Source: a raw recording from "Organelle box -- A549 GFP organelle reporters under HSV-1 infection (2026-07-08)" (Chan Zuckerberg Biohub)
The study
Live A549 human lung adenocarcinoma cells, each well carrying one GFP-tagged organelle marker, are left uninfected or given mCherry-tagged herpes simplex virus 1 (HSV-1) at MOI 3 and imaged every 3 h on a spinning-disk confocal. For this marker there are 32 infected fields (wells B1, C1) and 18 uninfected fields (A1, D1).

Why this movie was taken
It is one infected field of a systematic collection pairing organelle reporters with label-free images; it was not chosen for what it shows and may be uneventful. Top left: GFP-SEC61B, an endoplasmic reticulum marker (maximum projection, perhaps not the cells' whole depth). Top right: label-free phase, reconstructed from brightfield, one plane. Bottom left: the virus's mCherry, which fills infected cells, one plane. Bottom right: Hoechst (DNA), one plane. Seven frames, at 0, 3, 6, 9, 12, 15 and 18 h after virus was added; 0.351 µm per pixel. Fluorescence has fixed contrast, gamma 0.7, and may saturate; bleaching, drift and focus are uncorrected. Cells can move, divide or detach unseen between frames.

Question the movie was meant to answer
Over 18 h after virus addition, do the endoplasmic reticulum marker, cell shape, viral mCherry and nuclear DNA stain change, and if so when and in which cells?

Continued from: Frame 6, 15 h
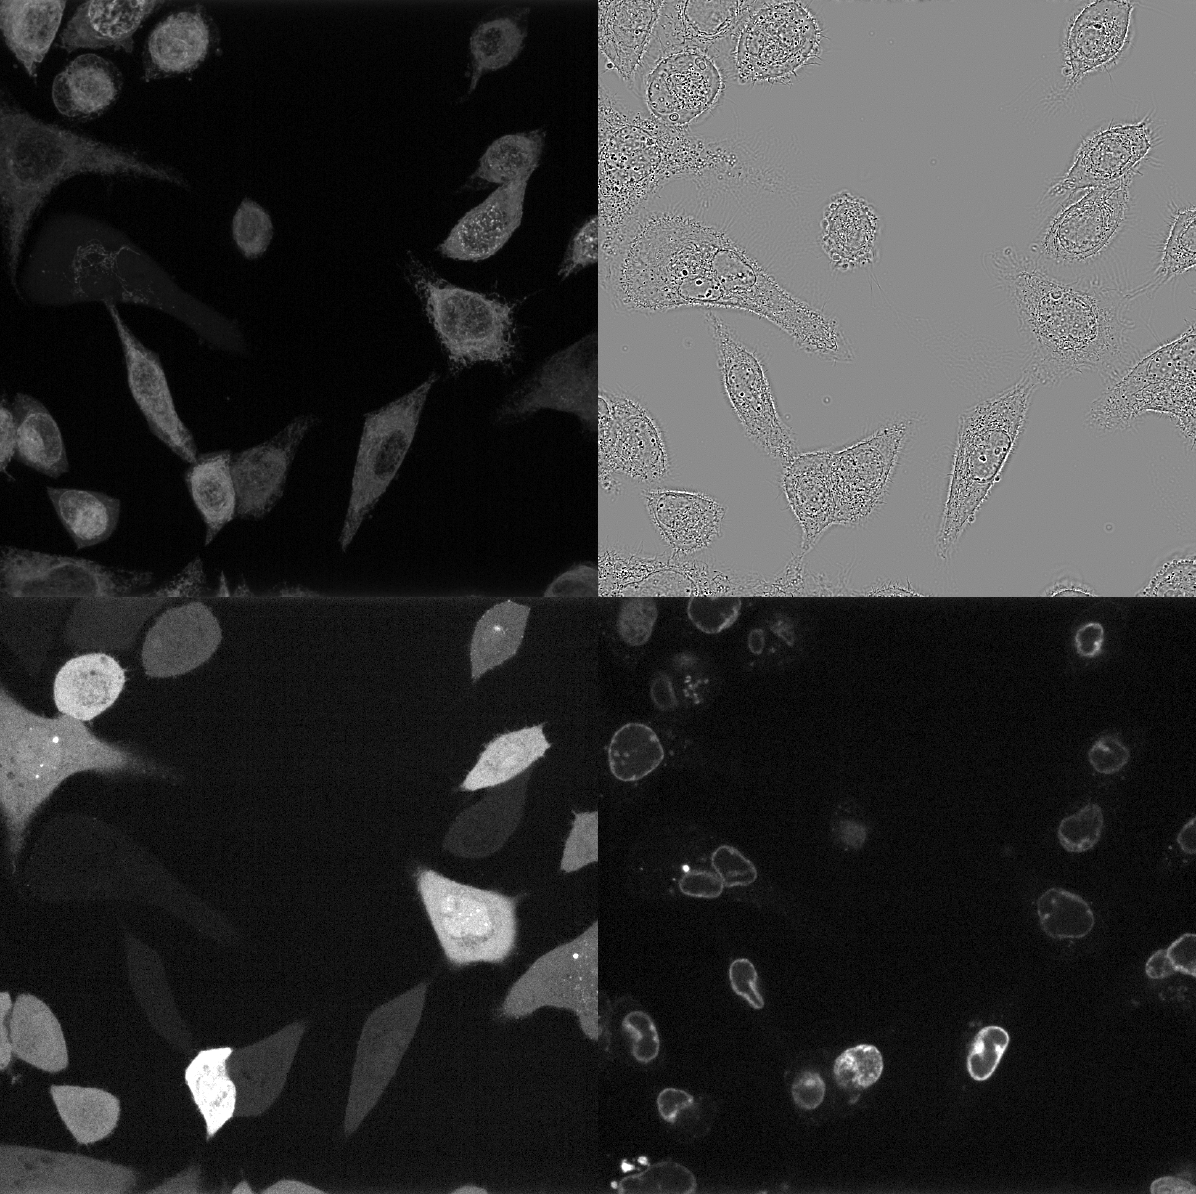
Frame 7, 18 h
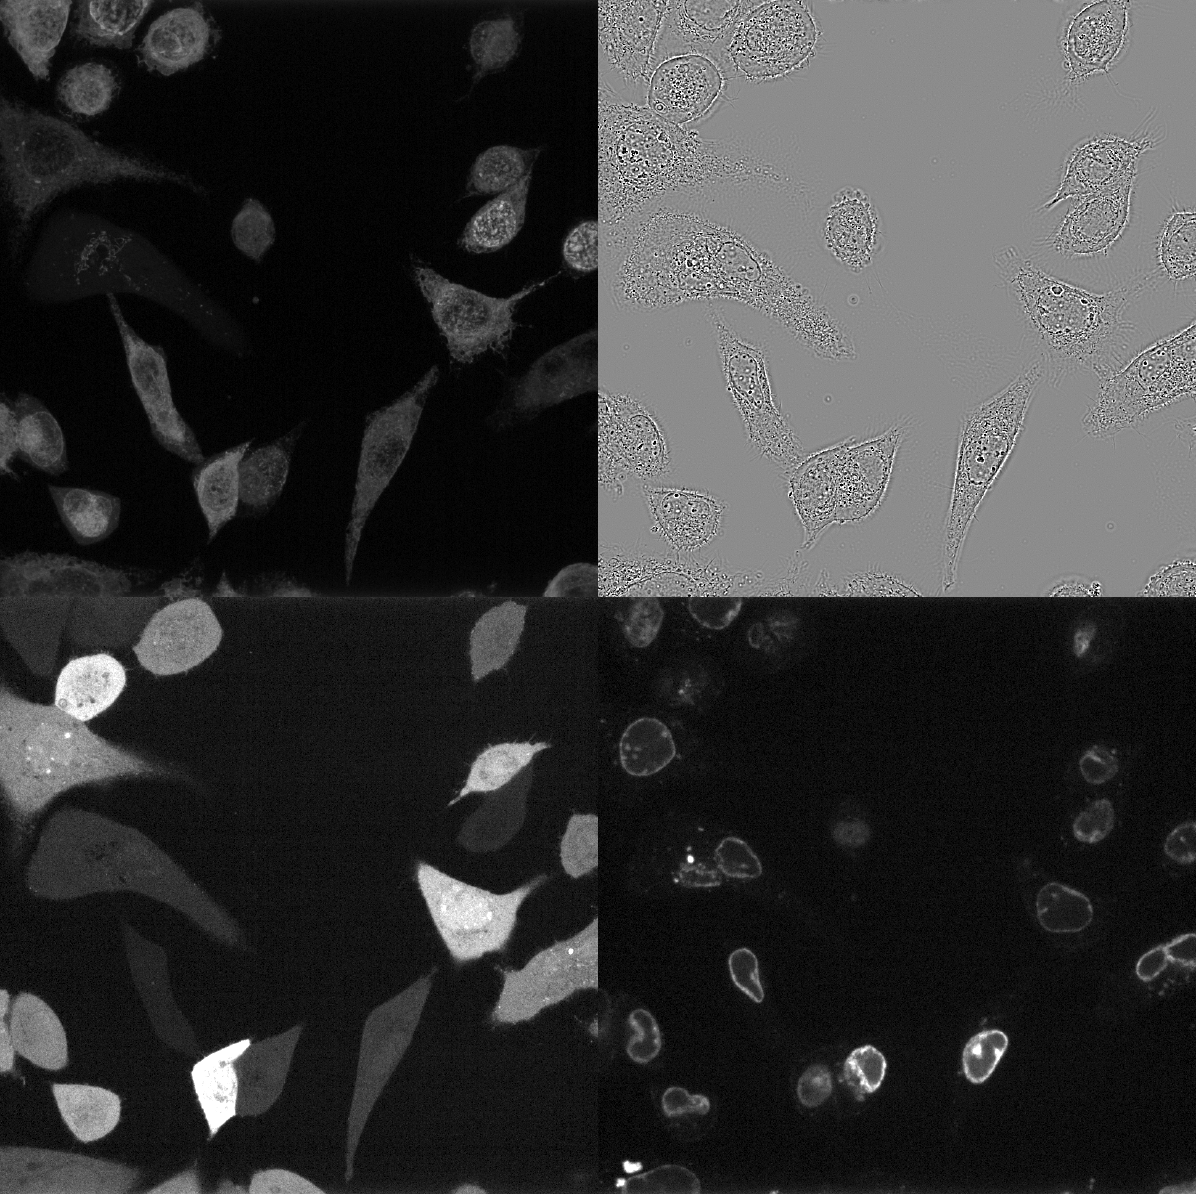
Infection is advancing without a further general collapse in cell shape. The binucleate cell's faint 15 h reporter has strengthened, confirming late viral expression, and its SEC61B-channel structures now cluster more tightly beside its nuclei. The Hoechst-bright cell touching the small cell has changed from mottled chromatin to a thick rim with clumps around a dim interior, though its mCherry remains weak. Replication compartments have probably expanded there, so reporter level alone does not track nuclear remodelling.

The former spindle cell keeps nuclear mCherry patches while it extends a thin arm and shows enlarged vacuole-like bodies beside its nucleus in phase, perhaps late stress. The weakly positive upper-right cell keeps its coarse SEC61B honeycomb over the nucleus, with mCherry no higher than at 15 h, and the right-edge cell has rounded with a similar, now bolder pattern. This membrane change therefore lasts and does not require strong reporter expression. The other Hoechst-bright cell lengthens further.

The blebbing cell remains attached, SEC61B-positive and mCherry-negative. It still carries blebs and stays near 200 µm², with a dim nucleus lacking a chromatin rim, so it has neither recovered nor lysed. No widespread lysis is visible by 18 h.

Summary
HSV-1 delivers its genome to the nucleus, switches on genes in a cascade and replicates there; from other work, it also uses the ER for its glycoproteins and the connected nuclear envelope for capsid exit. These A549 cells begin without detectable mCherry. They retract first: cell cover falls from 42 to 28% of the field by 6 h and stays there, although some rounded cells later respread. Viral expression is faint in a minority at 6 h, rises sharply by 9 h and recruits late starters through 15 h; the binucleate cell, faint at 15 h, is clearly positive by 18 h.

Chromatin moves toward the nuclear rim, most clearly in the small SEC61B-bright cell at 6 h, then in at least eight expressing cells by 9 h. This probably reflects expanding replication compartments. In the former spindle cell the nucleus enlarges and gathers mCherry patches by 15 h. SEC61B persists but redistributes: ER gathers around some nuclei by 12 h, and by 15 h it forms a coarse honeycomb across the nuclei of three cells, beginning at 12 h in one. Most cells remain attached, so infection advances asynchronously without visible mass lysis.

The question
All four change. mCherry is absent at 0 and 3 h, faint in a few cells at 6 h, strong at 9 h and present in nearly all visible cells by 18 h, except the blebbing cell. Hoechst shifts to nuclear rims from 6–9 h, later in the long cell (12 h), the binucleate cell (15 h) and one Hoechst-bright cell (18 h). Shape changes from 3 h, reversibly in individual cells and not in step with mCherry. SEC61B changes from 12–15 h in some cells.

Three uninfected fields from two wells behave differently: cells spread to cover 89–99% of the field, keep dividing, retain textured nuclei and show no nuclear honeycomb. Two other infected fields also retract, marginate chromatin and form the honeycomb. These changes therefore go with virus addition, although few wells were compared. General dimming of SEC61B and Hoechst also occurs without virus and should not be credited to it.

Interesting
1. Retraction precedes the reporter and can reverse. The formerly tailed upper-right cell is round at 6 h and elongated at 9 h; one Hoechst-bright cell is round at 9 h and a spindle by 15 h. Uninfected cells spread meanwhile, so entry, early viral proteins or the inoculum are likelier than imaging stress. I am confident of the difference, not its cause. Compare UV-inactivated virus and mock inoculum, imaging every few minutes.

2. SEC61B forms a honeycomb within the nuclear outline at 15–18 h, including in cells with weak mCherry. It could be membrane folded into the nucleus or ER lying over it. I am confident of the pattern, not its depth. Take z-stacks with a lamin and an inner-nuclear-membrane marker, and use electron microscopy.

3. Chromatin margination is strong in cells with weak mCherry: two rounded cells at 9 h, the long cell at 12 h, the binucleate cell at 15 h and a Hoechst-bright cell at 18 h. Replication may be uncoupled from reporter output, or low host expression capacity may limit the reporter. I am moderately confident. Track single cells in z-stacks and measure viral genomes by FISH, with and without a viral polymerase inhibitor.

